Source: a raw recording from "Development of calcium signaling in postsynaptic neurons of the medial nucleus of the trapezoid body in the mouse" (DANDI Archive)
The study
The authors image calcium in neurons of the medial nucleus of the trapezoid body (MNTB), an auditory brainstem relay driven by the calyx of Held, in slices from mice aged one day to three weeks. They give receptor agonists or trains of electrical stimuli and ask how receptor-mediated calcium signalling changes with age; hearing begins at about day 12.

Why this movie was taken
It is one of many recordings in this age comparison, not chosen for what it shows. NMDA, an agonist of NMDA-type glutamate receptors, was applied to a slice from a postnatal day 14 female; time and dose are not stored. Left: widefield GCaMP fluorescence (brighter when calcium rises), uncorrected for bleaching. Right: smoothed change from the first 40 s, roughly bleaching-corrected; dark grey is none, black -6.7%, white +20.2%. Paired light and dark edges suggest movement, slowly darkening cells possible bleaching, and bands or uniform shifts possible optical effects. Motion is uncorrected. The clip runs 0 to 595 s in 100 frames, about 6 s apart (every second raw frame, pixels binned 4x4). Scale is not recorded; the view may be rotated or mirrored.

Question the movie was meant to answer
Does calcium in MNTB neurons at this age change when NMDA is applied, and if so in which cells and when?

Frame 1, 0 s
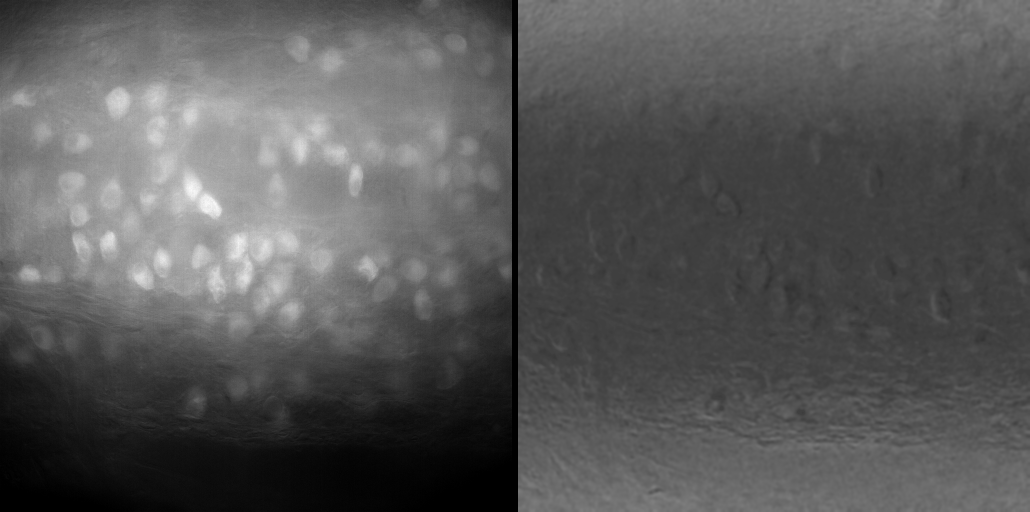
These are principal neurons of the MNTB, the inhibitory relay that helps the brainstem compare sounds at the two ears. Several dozen rounded to oval GCaMP-bright cell bodies lie in a broad band, and the streaks beside the band are probably passing axon bundles. In other work, each principal neuron is driven by one calyx of Held, whose glutamate opens fast AMPA receptors and slower, calcium-permeable NMDA receptors. NMDA receptors need agonist, co-agonist and enough depolarization to relieve magnesium block, so added NMDA could raise calcium directly and also through voltage-gated channels, until pumps, exchangers and buffers restore it. Most accounts say NMDA receptors in these cells are reduced around hearing onset and sit largely beside rather than within the synapse (PMC6961283), where an applied agonist can still reach them; other work reports that their currents persist and become faster (cited in PMC3289649). At day 14, about two days past hearing onset, the test is how much of this calcium route remains.

For now the neurons appear to be at rest: no soma stands out as filled with a calcium rise, and the change map is nearly flat across the cell band. The thin paired edges around some somata fit slight tissue movement, and the broad lighter margins, which follow no cells, are probably optical. Brightness differs between somata, but this may reflect expression level or depth as much as resting calcium.

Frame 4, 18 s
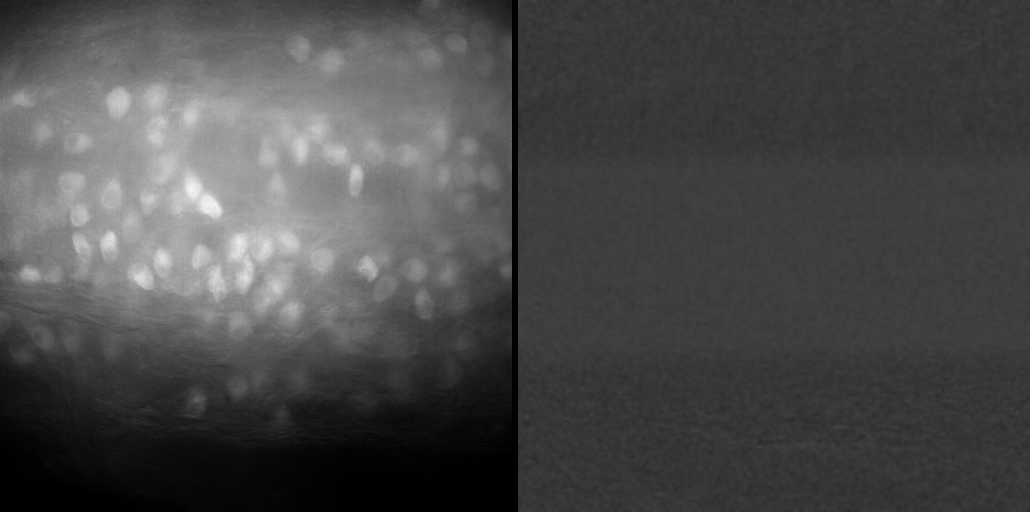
The principal neurons stay at their resting calcium level through the first 18 s: no soma brightens or dims as a whole, and the change map is now almost featureless across the cell band. The paired edges around the somata and fibres faded steadily because the tissue is creeping sideways at a constant, very slow rate and is now passing through its average baseline position. These frames fall within the 40 s baseline, so the flatness is partly built in, but a neuron with a sizeable sustained rise should still stand out from its neighbours.

The lighter margins vanished abruptly between 12 and 18 s, leaving a straight-edged band that ignores cell outlines. This favours an illumination or camera effect over anything in the tissue.

The quiet suggests that little NMDA is acting yet, or that it has not produced a visible response. It does not rule out brief calcium transients from single spikes, which smoothing and sampling every 6 s could miss.

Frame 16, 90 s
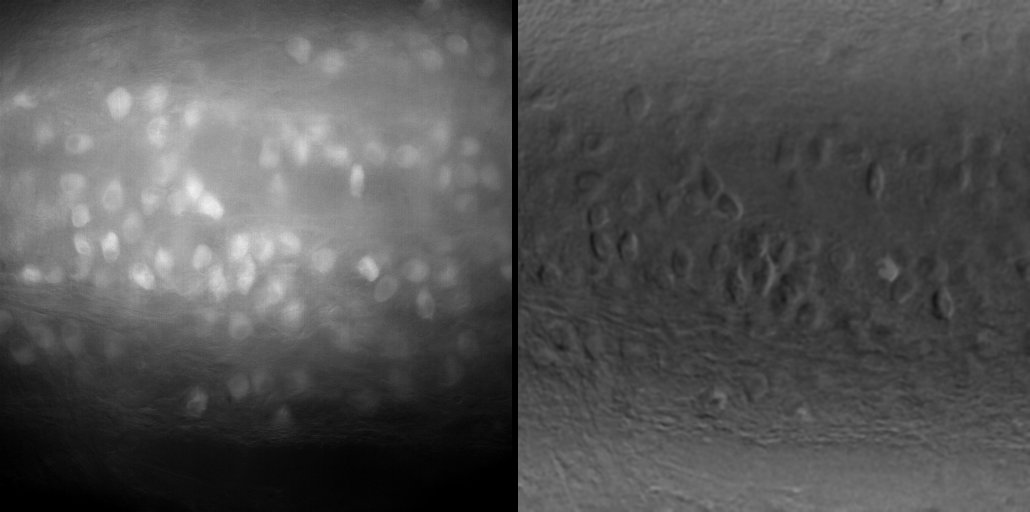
Most principal neurons still show no convincing calcium rise, but one soma inside the cell band is gradually becoming an exception. It brightens across its body, faintly at 30 s and more strongly through 90 s, while its neighbours mainly gain paired edges. A slow climb in one cell could be calcium entry outpacing clearance, perhaps in a stressed neuron or one with unusually strong NMDA-receptor input, but a shift in focus could contribute. It was already faint within the baseline, and without an application time it cannot be assigned to NMDA. Two small spots beyond the band also brighten, less clearly.

The edges around somata and fibres strengthen together, so the slice is still creeping away from its baseline position, though by only a small fraction of a soma so far. Several clustered somata look darker inside, which fits drift, defocus or bleaching better than a calcium fall. A coordinated NMDA response across the nucleus is not visible so far.

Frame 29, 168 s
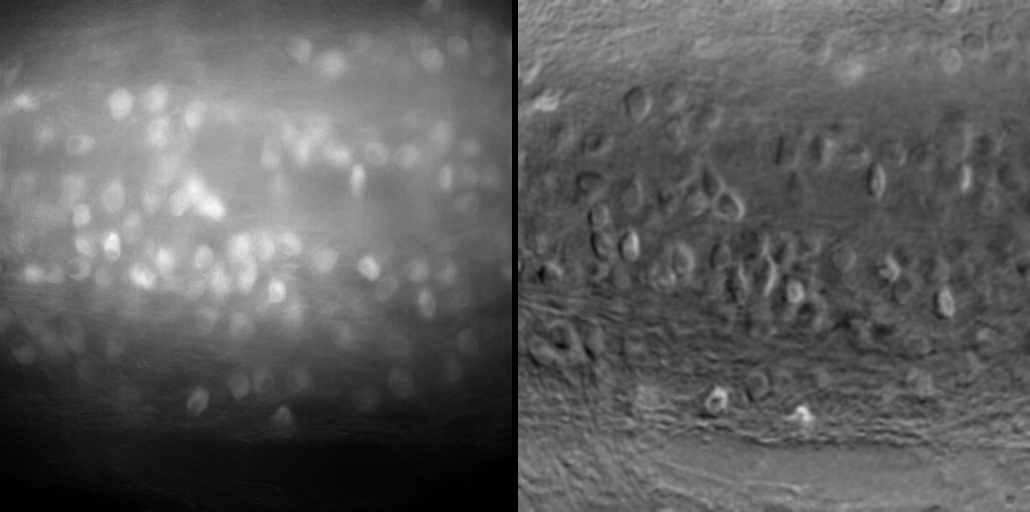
Calcium now rises in a scattered subset of neurons, the first change here that looks like a response to NMDA. From 90 to 156 s the cells show mainly strengthening drift edges. The first brightening appears at 162 s, and by 168 s about a fifth of the somata clearly stand out more from their surroundings: one in the dense cluster most clearly, others on both sides of the band, and the two spots beyond it more strongly. Drift fits poorly, because the edges around unresponsive neighbours barely change in those 12 s.

Near-simultaneous onset in separated cells suggests a shared cause, probably NMDA reaching the slice, although its timing is not recorded. Calcium may be entering through NMDA receptors, with voltage-gated channels adding to it. Many neurons do not yet stand out, perhaps because they have fewer receptors, stronger magnesium block or later drug access. The tissue as a whole also lifts by about 2%; tissue beyond the cells lifts in the same steps, so part of this is optical and only the gain of somata over their surroundings is safe evidence.

The soma I singled out at 90 s had stopped climbing well before this onset and showed a dark flank, so drift or focus explains its early rise better than steady calcium entry.

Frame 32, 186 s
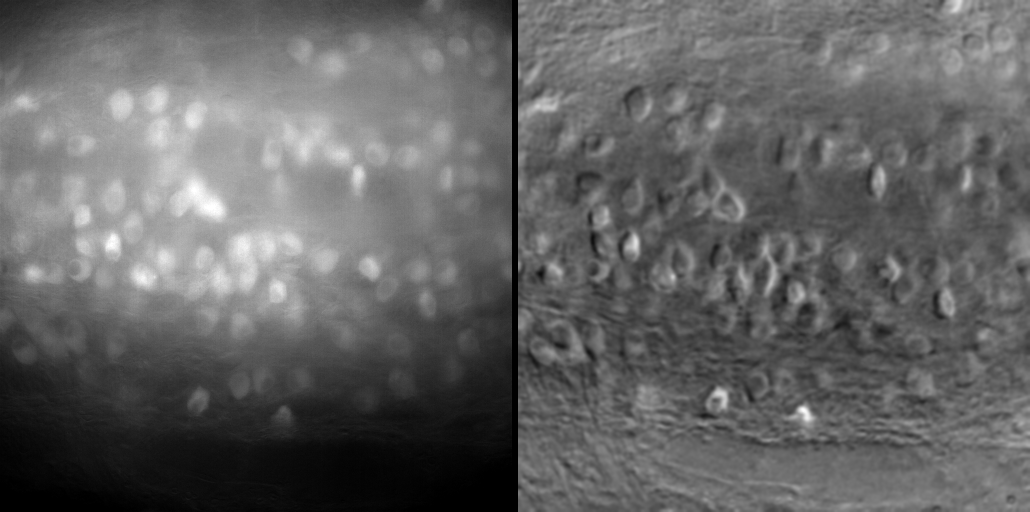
The calcium response is recruiting principal neurons across the nucleus, so most of the cells that were unchanged at 168 s were late rather than unresponsive. The signal climbs at every step from 168 to 186 s without a pause. Somata brighten on opposite sides of the nucleus, including a small group near its outer margin and one at the very edge of the view. By 186 s well over half of the somata stand out more from their surroundings than they did before onset, while very few stand out less. Movement or a simple change of light should not favour brightening so one-sidedly.

Some recruits brighten as nearly complete rings, as expected if calcium rises in cytoplasm around a nucleus that excludes GCaMP, although focus could contribute. The staggered onsets probably reflect NMDA reaching cells at different depths, or differing thresholds for relieving magnesium block; no clear wavefront separates these. The tissue between the somata also brightens, most visibly as a soft patch at one side, and may include deeper cells and neuropil.

The rise in any one cell is still modest, a few per cent, and a minority of neurons remain flat. The earliest responders mostly hold their signal, suggesting continued entry or slow clearance.

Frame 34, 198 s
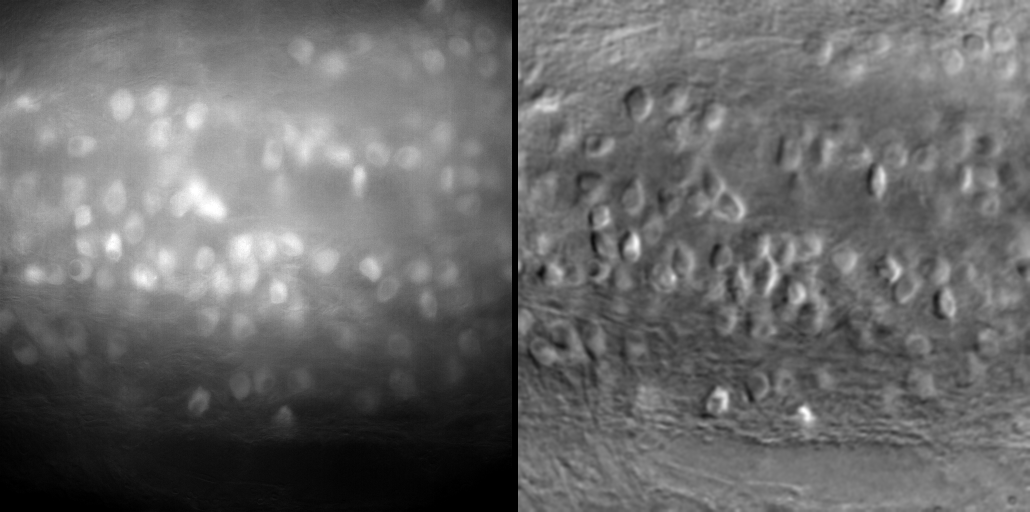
Calcium is now raised across most of the nucleus, and this looks like the strongest coordinated signal so far. By 198 s about seven in ten somata stand out more from their surroundings than before onset, and the cell band as a whole is about 4% brighter. By 192 s, two neighbouring somata near one end of the nucleus brighten, one as a ring, and some cells in and beside the dense cluster also become slightly brighter. Most of these hold at 198 s. As NMDA accumulates, more cells probably reach the depolarization that relieves magnesium block, though network excitation from already active cells could also contribute.

The tissue between somata keeps brightening too, and the soft patch seen at 186 s stays raised, although it now stands out less from its brighter surroundings. This could be calcium in dendrites and other neuropil or blurred light from deeper responding cells; widefield imaging cannot separate them.

The slice shifts sideways between 192 and 198 s, its largest single step so far, and dark edges deepen along the same flank of many somata. Brightening confined to the opposite flank should not be counted as calcium. Movement has quickened several-fold since the calcium rise began, so swelling of the tissue or a disturbance from the solution change may be involved.

The two early responders beyond the band remain raised, while a minority of neurons still show only edges.

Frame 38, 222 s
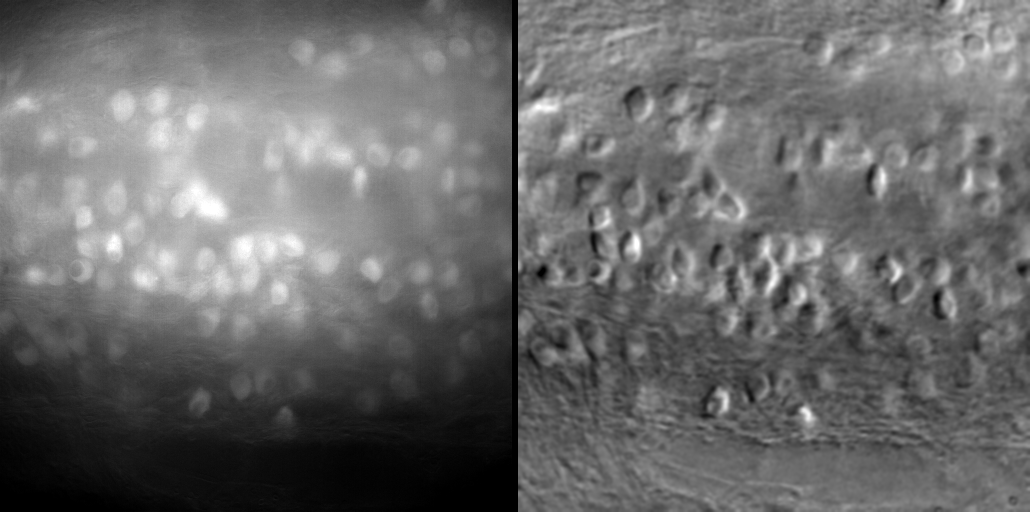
The somata have passed their sharpest contrast, yet the nucleus as a whole is still brightening, so the response is approaching a plateau rather than ending. From 198 to 222 s no clear new group of principal neurons stands out. The strongest responder in the dense cluster loses part of its filled signal in small steps, a ring-like soma nearby fades, and the brighter of the two cells beyond the band also weakens. The later recruits near one end of the nucleus mostly hold. Meanwhile the central cell band climbs to about 5% above its level before onset, against only about 1% in the darkest cell-free tissue, and the lift follows the nucleus. That pattern fits calcium in neurons and neuropil much better than a change in lamp brightness.

In the early cells, extrusion and buffering are probably starting to match or exceed calcium entry. NMDA-receptor desensitization or calcium-dependent inactivation could reduce that entry, but the movie cannot separate these. Deeper cells and dendrites may still be filling as NMDA penetrates the slice. The slice is still drifting, with dark flanks deepening on many somata, so part of the fall in soma contrast is movement or focus.

The rise is small in amplitude and uneven from cell to cell, but it spans the nucleus.

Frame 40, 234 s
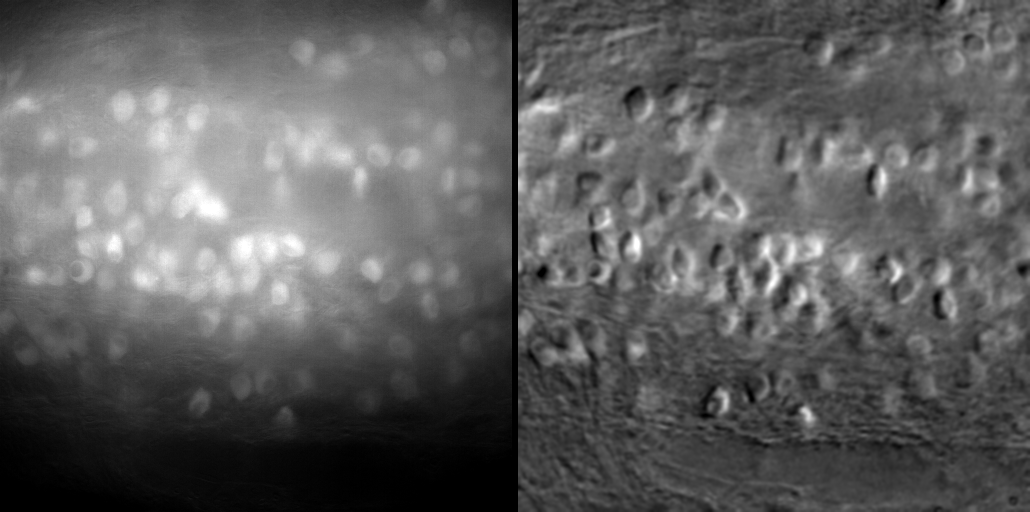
The nucleus sits near a calcium plateau, with a few principal neurons still climbing while most hold. A soma in the sparse group beside the main band is the clearest: it begins to brighten by 228 s and is filled across its body by 234 s. A ring appears around another on the same side farther along, and a few cells in and near the dense cluster gain signal. Only about one soma in ten gains appreciably, nearly as many lose a little, and the drift edges of neighbours hardly alter, so this is late recruitment in single cells rather than a second response.

Tissue on both sides of the nucleus darkens by several per cent in the last step, while the central band stays level. That darkening crosses cells and cell-free tissue alike and is probably optical; it cannot explain the gains but exaggerates the contrast of cells lying in it, including the sparse group.

These late cells may have just crossed the depolarization that relieves magnesium block, or NMDA may only now be reaching them; spontaneous activity is also possible. A rise over two frames leaves open whether it lasts.

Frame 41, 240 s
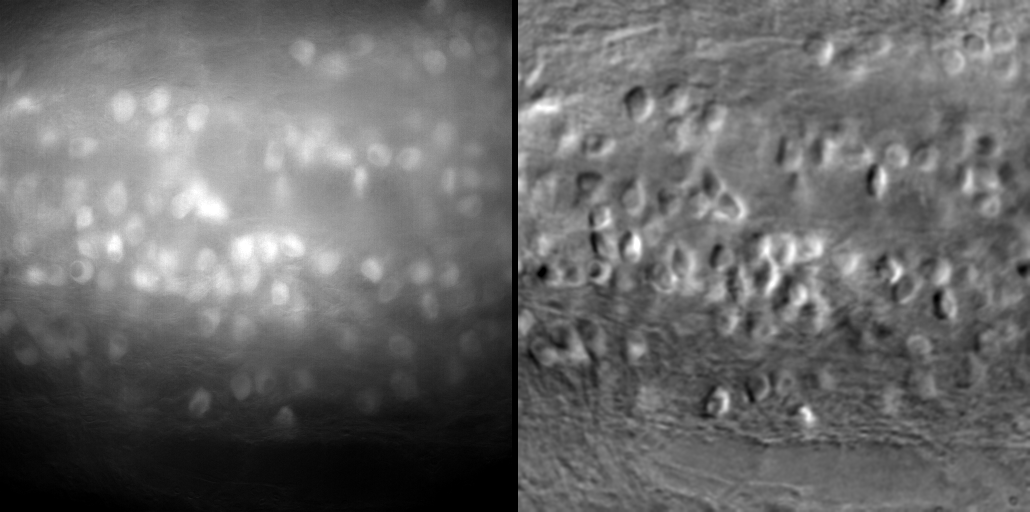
The principal neurons that gained calcium by 234 s are still raised at 240 s, so those rises were not single-frame flickers. The soma in the sparse group beside the main band stays filled, the ring farther along that side persists, and the raised cells in and around the dense cluster keep their pattern. No further neuron clearly joins, and none clearly falls back.

The broad darkening I noted at 234 s largely reverses, and even the cell-free tissue at the margin lightens. This supports an optical cause rather than calcium leaving the neuropil, and slight brightening of cells in this step should not be counted as new entry.

A plateau over 6 s suggests that calcium entry and clearance are roughly balanced in the responding cells, probably with NMDA still present, although slow extrusion after a brief entry would look the same. Drift edges barely change, and many neurons still show only those edges.

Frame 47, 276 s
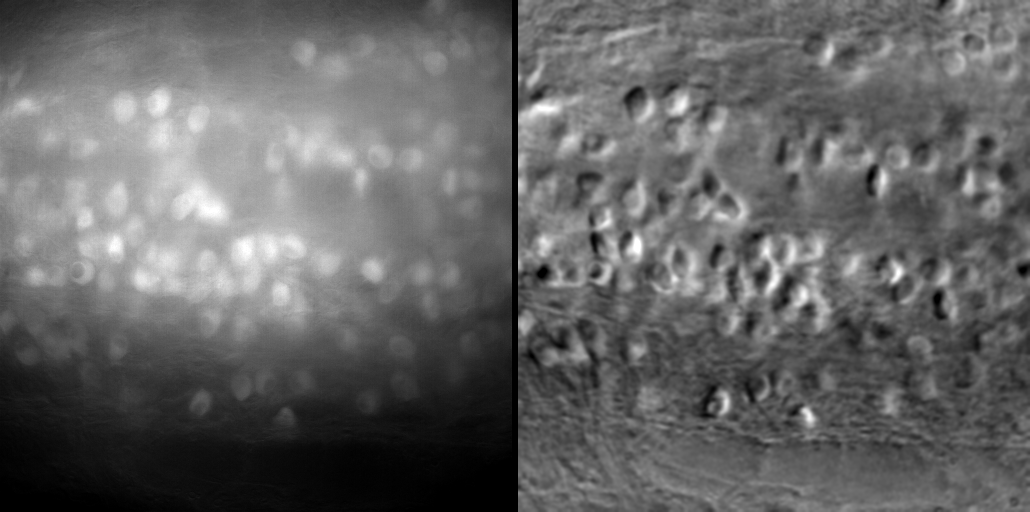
Calcium across the nucleus has reached its plateau and begins to slip. The cell band stays near its highest level to about 264 s, roughly 6% above its level before onset, then loses about 1% by 276 s. Within it the response turns over cell by cell: about half of the somata lose contrast while a minority gain. The clearest new rise is in one of a pair of large somata on the opposite side of the band from the sparse group. It fills gradually from about 240 to 264 s and stays raised at 276 s, while its close neighbour keeps only a dark interior and a bright edge, so shared movement explains it poorly. A blurred, probably deeper cell in the sparse group also lightens and holds.

Meanwhile several earlier responders fade: somata along the top of the dense cluster lose some filled signal, and the ring I described at 234 s weakens. Clearance probably now matches or exceeds entry in these cells, through extrusion, receptor inactivation or NMDA washing out, although drift and slowly softening focus contribute to their darker flanks. Late entry beside recovering cells fits uneven drug access or thresholds, but spontaneous activity remains possible.

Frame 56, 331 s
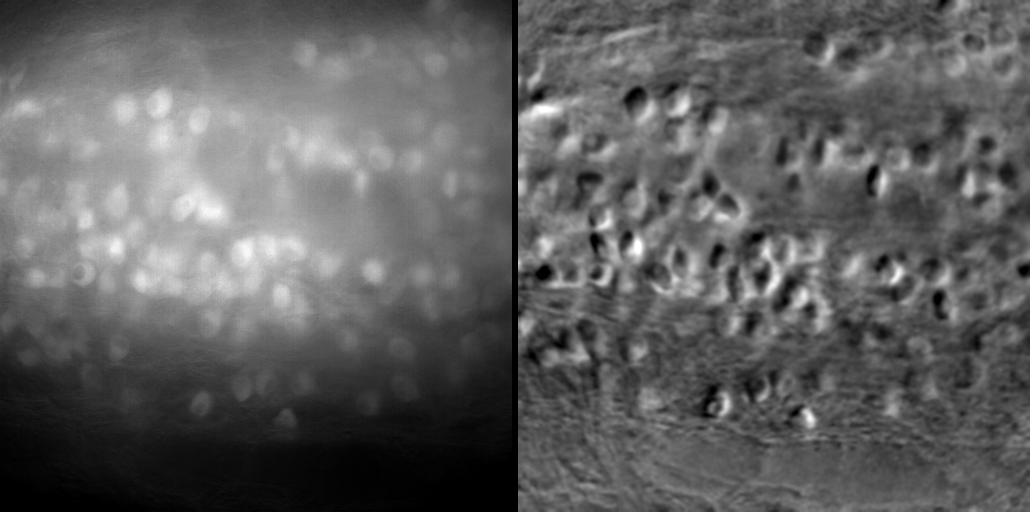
Calcium recruitment appears to have ended, and the whole nucleus is drifting slowly back toward baseline. From 276 to 331 s no soma clearly joins. The cell band loses about 1.5%, roughly a quarter of its rise, and most somata lose contrast against their surroundings. Rings around several cells toward one end of the nucleus lose their filled or complete look in small steps, and bright cells along the top of the dense cluster dim further. The late riser in the pair of large somata also gives back part of its signal but is still raised, as is the blurred cell in the sparse group, so recovery is uneven.

Clearance probably now slightly exceeds entry in most responders, whether because NMDA is leaving or receptors are inactivating. A decline this slow would fit continuing entry, since pumps and exchangers usually clear a brief load within seconds. However, the slice is also shifting and losing sharpness, with dark interiors and flanks deepening even in cells that showed no rise, so part of the fading of single somata is movement or focus. The broad fall is less sensitive to sideways movement, though bleaching adds to it.

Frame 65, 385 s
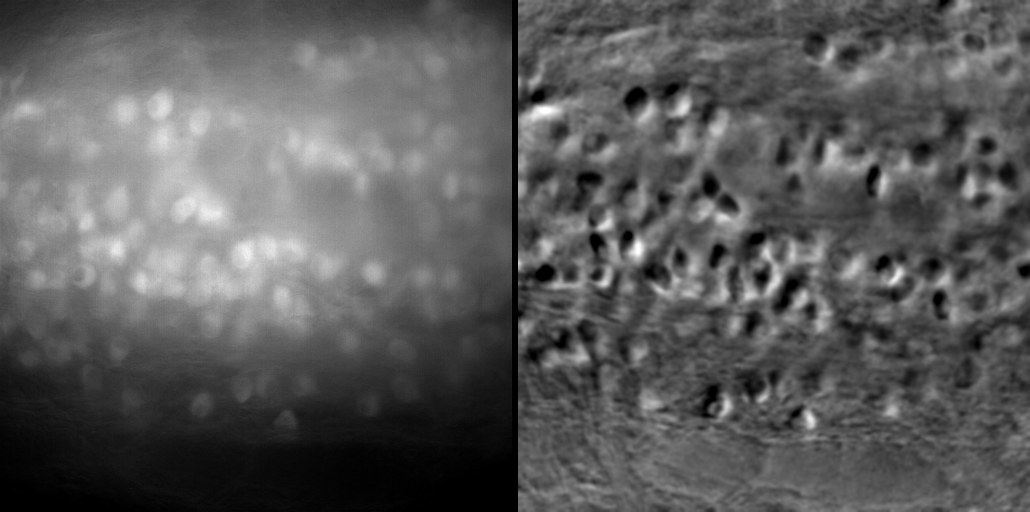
The principal neurons continue their slow return toward baseline, and no soma clearly joins the response between 331 and 385 s. The cell band loses a further 1.5% or so, while cell-free tissue beyond it stays level, so the fall belongs to the nucleus. Filled or ring-like signals weaken around several cells toward one end of the nucleus and along the top of the dense cluster. The late riser in the pair of large somata, still raised at 331 s, now loses signal along one flank. The blurred cell in the sparse group and another farther along that side still stay raised, though more weakly.

Clearance probably still slightly exceeds calcium entry in most responders, with declining NMDA or receptor inactivation as possible reasons. The loss is gradual, with no abrupt end that would mark washout.

Drift makes the size of this recovery uncertain in single cells: dark flanks deepen together on many somata, including cells that showed no rise, most clearly by 385 s. The late riser's partial fading shares that pattern, so it may be movement as much as falling calcium. Darker-than-baseline interiors should not be read as calcium dropping below rest.

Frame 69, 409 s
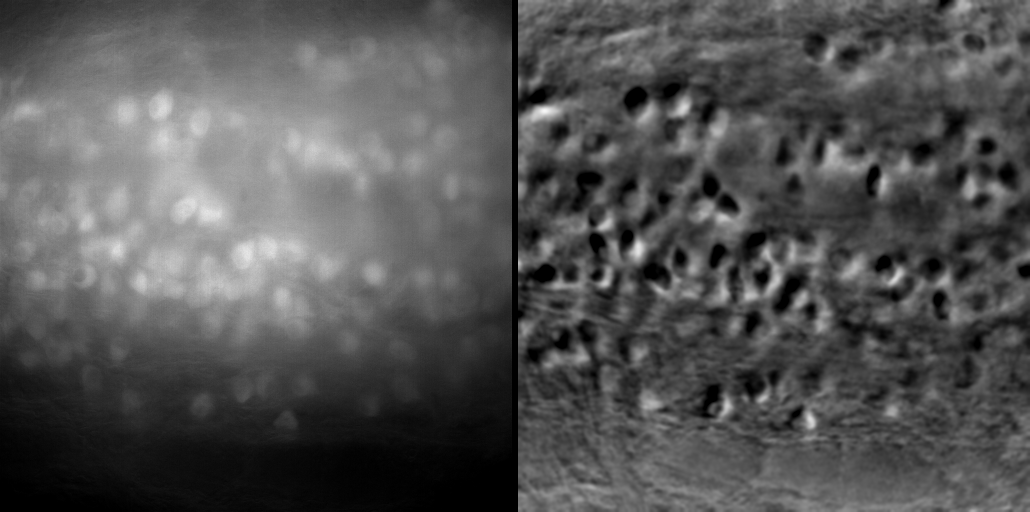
The nucleus now loses signal faster than at any earlier point: between 385 and 409 s the cell band falls by about 2%, returning to roughly the brightness it had just before the rise began. The fall follows the band, being weaker in the fibre region and nearly absent in cell-free tissue, so it is not simply less light. No soma fills, and most lose contrast against their surroundings. The cell farther along the sparse group is a little fainter than at 385 s, and one soma at the edge of the dense cluster loses some of the light rim around its dark interior.

A quicker decline across somata and surrounding tissue together fits calcium clearance with less fresh entry, as if NMDA were leaving the slice or its receptors had become less active; the movie does not record which.

Focus could produce part of the fading in single cells, since dark interiors deepen in many of them, including ones that showed no rise, while the bright crescents on their opposite flanks stay in place. Because bleaching also lowers the signal, a return to the earlier brightness does not prove that calcium is fully back to rest.

